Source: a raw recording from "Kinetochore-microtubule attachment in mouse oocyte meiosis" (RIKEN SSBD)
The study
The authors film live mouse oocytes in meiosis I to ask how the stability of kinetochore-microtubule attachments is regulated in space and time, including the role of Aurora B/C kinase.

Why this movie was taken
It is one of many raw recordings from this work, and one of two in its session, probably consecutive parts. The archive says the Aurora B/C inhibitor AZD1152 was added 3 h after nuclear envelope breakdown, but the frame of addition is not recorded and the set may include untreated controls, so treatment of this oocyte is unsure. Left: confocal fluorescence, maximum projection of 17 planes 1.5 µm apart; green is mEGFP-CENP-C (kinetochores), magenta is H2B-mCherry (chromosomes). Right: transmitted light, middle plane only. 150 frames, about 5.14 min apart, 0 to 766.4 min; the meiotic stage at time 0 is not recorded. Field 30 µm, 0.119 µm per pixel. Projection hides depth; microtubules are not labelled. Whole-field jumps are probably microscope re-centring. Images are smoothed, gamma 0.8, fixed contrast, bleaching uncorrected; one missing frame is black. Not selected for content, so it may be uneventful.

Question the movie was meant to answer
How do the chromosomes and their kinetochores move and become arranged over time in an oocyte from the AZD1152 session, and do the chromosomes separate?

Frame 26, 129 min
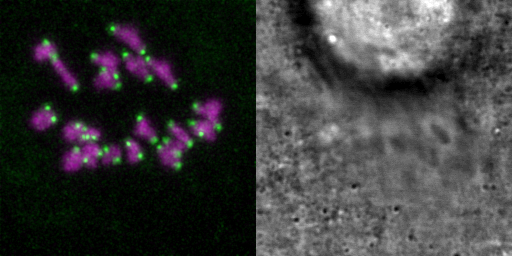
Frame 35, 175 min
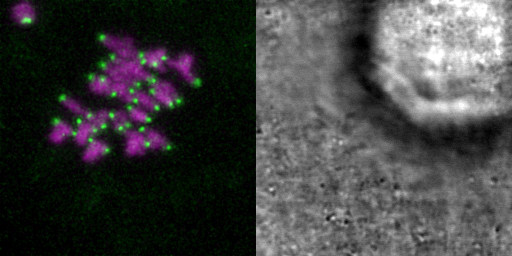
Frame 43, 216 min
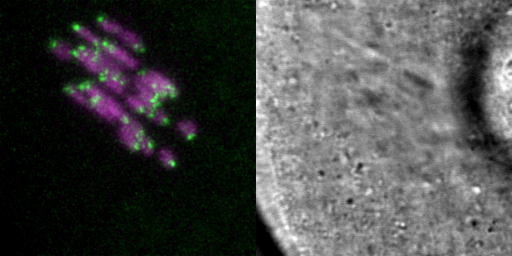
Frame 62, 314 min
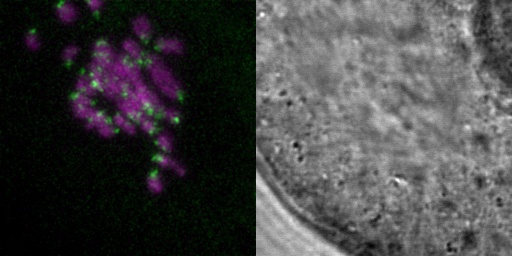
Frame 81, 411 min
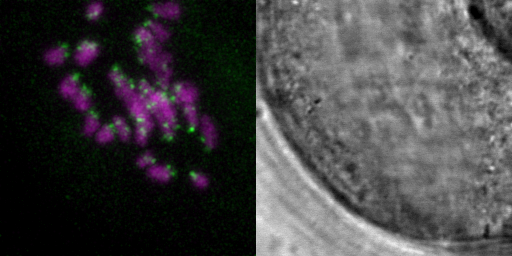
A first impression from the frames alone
Some bivalents may pass through anaphase I unseparated and be stretched again on the second spindle. Seen: at 216 min long parallel chromatin strands still run between the two kinetochore-rich sides, including one body with CENP-C at both ends. After the sets rejoin, slender bodies roughly 5 to 7 µm long lie parallel at 314 and 350 min, some with CENP-C at a tip, much longer than the stubby bodies around them. Later frames show about 25 to 30 separate bodies, fewer than the 40 expected from complete homologue separation, although overlap could hide many. Inference: residual arm cohesion or entangled DNA may have kept some homologues joined, which could also explain the bridge and the failed extrusion.

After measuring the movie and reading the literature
Isolated chromosomes look separated after failed division
In two mouse eggs that failed to divide and whose chromosome sets rejoined, the chromosomes that could be weighed on their own carried about half the DNA label of a joined pair, which suggests that most pairs had come apart, but the long rods in the crowded middle could not be resolved.

The decisive tests are missing. Rods could not be followed in depth, and no spreads or cohesin staining exist for this oocyte. What follows narrows the idea without closing it.

The images behind it are real. Parallel strands cross the anaphase figure, one body has kinetochores at both ends, the sets rejoin without a polar body, and slender rods appear at frames 62 and 66-70.

The low body count is not evidence. The same segmentation finds only 9-20 bodies when 20 bivalents are present. Label per body is better. Isolated bodies carry about 1/19 of total H2B in meiosis I, near the true 1/20, then 1/37 and 1/33 after anaphase. The sibling oocyte goes from 1/20 to 1/39. Bodies with widely spaced kinetochores fall from 53 of 90 to 13 of 102 and 32 of 158. In 2 of 2 oocytes followed past anaphase, then, isolated bodies are mostly dyads. They make up only about 12% of the label per frame, and filters drop some long bodies, so extending this to all 20 pairs is inference.

The rods remain ambiguous. Those at frames 66-70 last about 20 minutes and hold one bivalent's worth of label, which favours the reader, but random strips in the same core hold as much. One rod has a chromatin dip, another several internal kinetochore clusters, and the proximal ends are hidden. Of eight later elongated bodies in this movie, five resolve into two bodies and three do not. Only frame 98 is seen as two dyads apart, touching, then apart. None of the eight comes from the claimed frames, and at frames 86-88 two bodies touch, part and touch again, which could mean a thread.

Maximum projection could produce apparent rods by lining up or overlapping dyads. It also lowers the total label in crowded frames, which raises each body's fraction and so works against the halving I report. Preference for small isolated chromosomes would work for it.

The cause of the failed extrusion is untested here, and drug treatment is not confirmed. The nearest paper I opened reports retracted polar bodies and univalents after Aurora B/C block (PMC3937256). That makes separated homologues after failed division known; a live label estimate in two oocytes is all that is added. A title on Aurora B and chiasma resolution could point the other way and was not opened. The source paper was unavailable beyond its abstract.

I put about 80% on separated dyads, in line, overlapping or stretched, and about 15% on one or a few surviving bivalents.

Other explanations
1. One or a few bivalents survive and are stretched again: about 15%. For: rod mass and persistence, and hidden proximal ends. Against: random strips in the same core give the same mass (median 0.051-0.057 for 5.5 µm, 0.037-0.046 for 4 µm), so mass is not diagnostic either way; no rod shows clean kinetochores at both ends.

2. Most bivalents unseparated: about 5%. Against: halved mass of isolated bodies. Not excluded outright, because isolated bodies sample about 12% of the label per frame and could favour chromosomes that separated.

3. DNA entanglement or residual threads between dyads: about 5-10%, overlapping rival 1. Untested. The repeated contact at 86-88 is compatible with it.

4. A bridge caused the failed extrusion: under 5%; cause untested. Published Aurora B/C loss gives retracted polar bodies and univalents.

5. Drift or spliced frames: under 2%; structures persist over consecutive frames.

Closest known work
Nearest opened: PMC3937256 (Balboula & Schindler 2014; passages). Same: AURKC-DN, blocking Aurora B and C, gives started then retracted polar bodies, likened to ZM447439 and AZD1152; all such oocytes contain univalents, read as separated homologues. Differs: mutant protein, univalents scored in fixed cells. Left as new: only a live estimate of label per chromosome in two oocytes, no new principle.

PMC4534787 (review; passages opened). Same: Aurora B/C loss, including high-dose AZD1152, with premature segregation and cytokinesis failure. Differs: no mass measurement or rod tracking.

PMC11461192 (Aurora knockout map; passages opened). Related genetics; nothing on rods in the passages read.

PMC2903667 (Yang 2010), PMC2995614 (Sharif 2010) and PMC3421190: tried, not available.

Vogt 2009, Aurora B and chiasma resolution: title only, in a reference list; might support unresolved chiasmata.

PMC5827026: abstract only. Same: Aurora B acts on REC-8 to release cohesion. Differs: C. elegans.

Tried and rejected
Body counting by watershed: undercounts known bivalents. CENP-C spot number: four sister kinetochores per homologue pair whether joined or not. Rod H2B against isolated dyads (2.2-3.5 times): random core strips give equal values. Mass of elongated bodies: in the second movie 9 of the 12 longest later ones hold 0.022-0.042 and 3 hold 0.051-0.070, but its elongated meiosis I bodies run 0.031-0.070, so the ranges overlap. Two hand-placed meiosis I reference strips and the frame 8 profile missed their targets and were not used. Not run: the mass test without its area limit (9 µm²) and solidity limit, which excludes some long bodies.

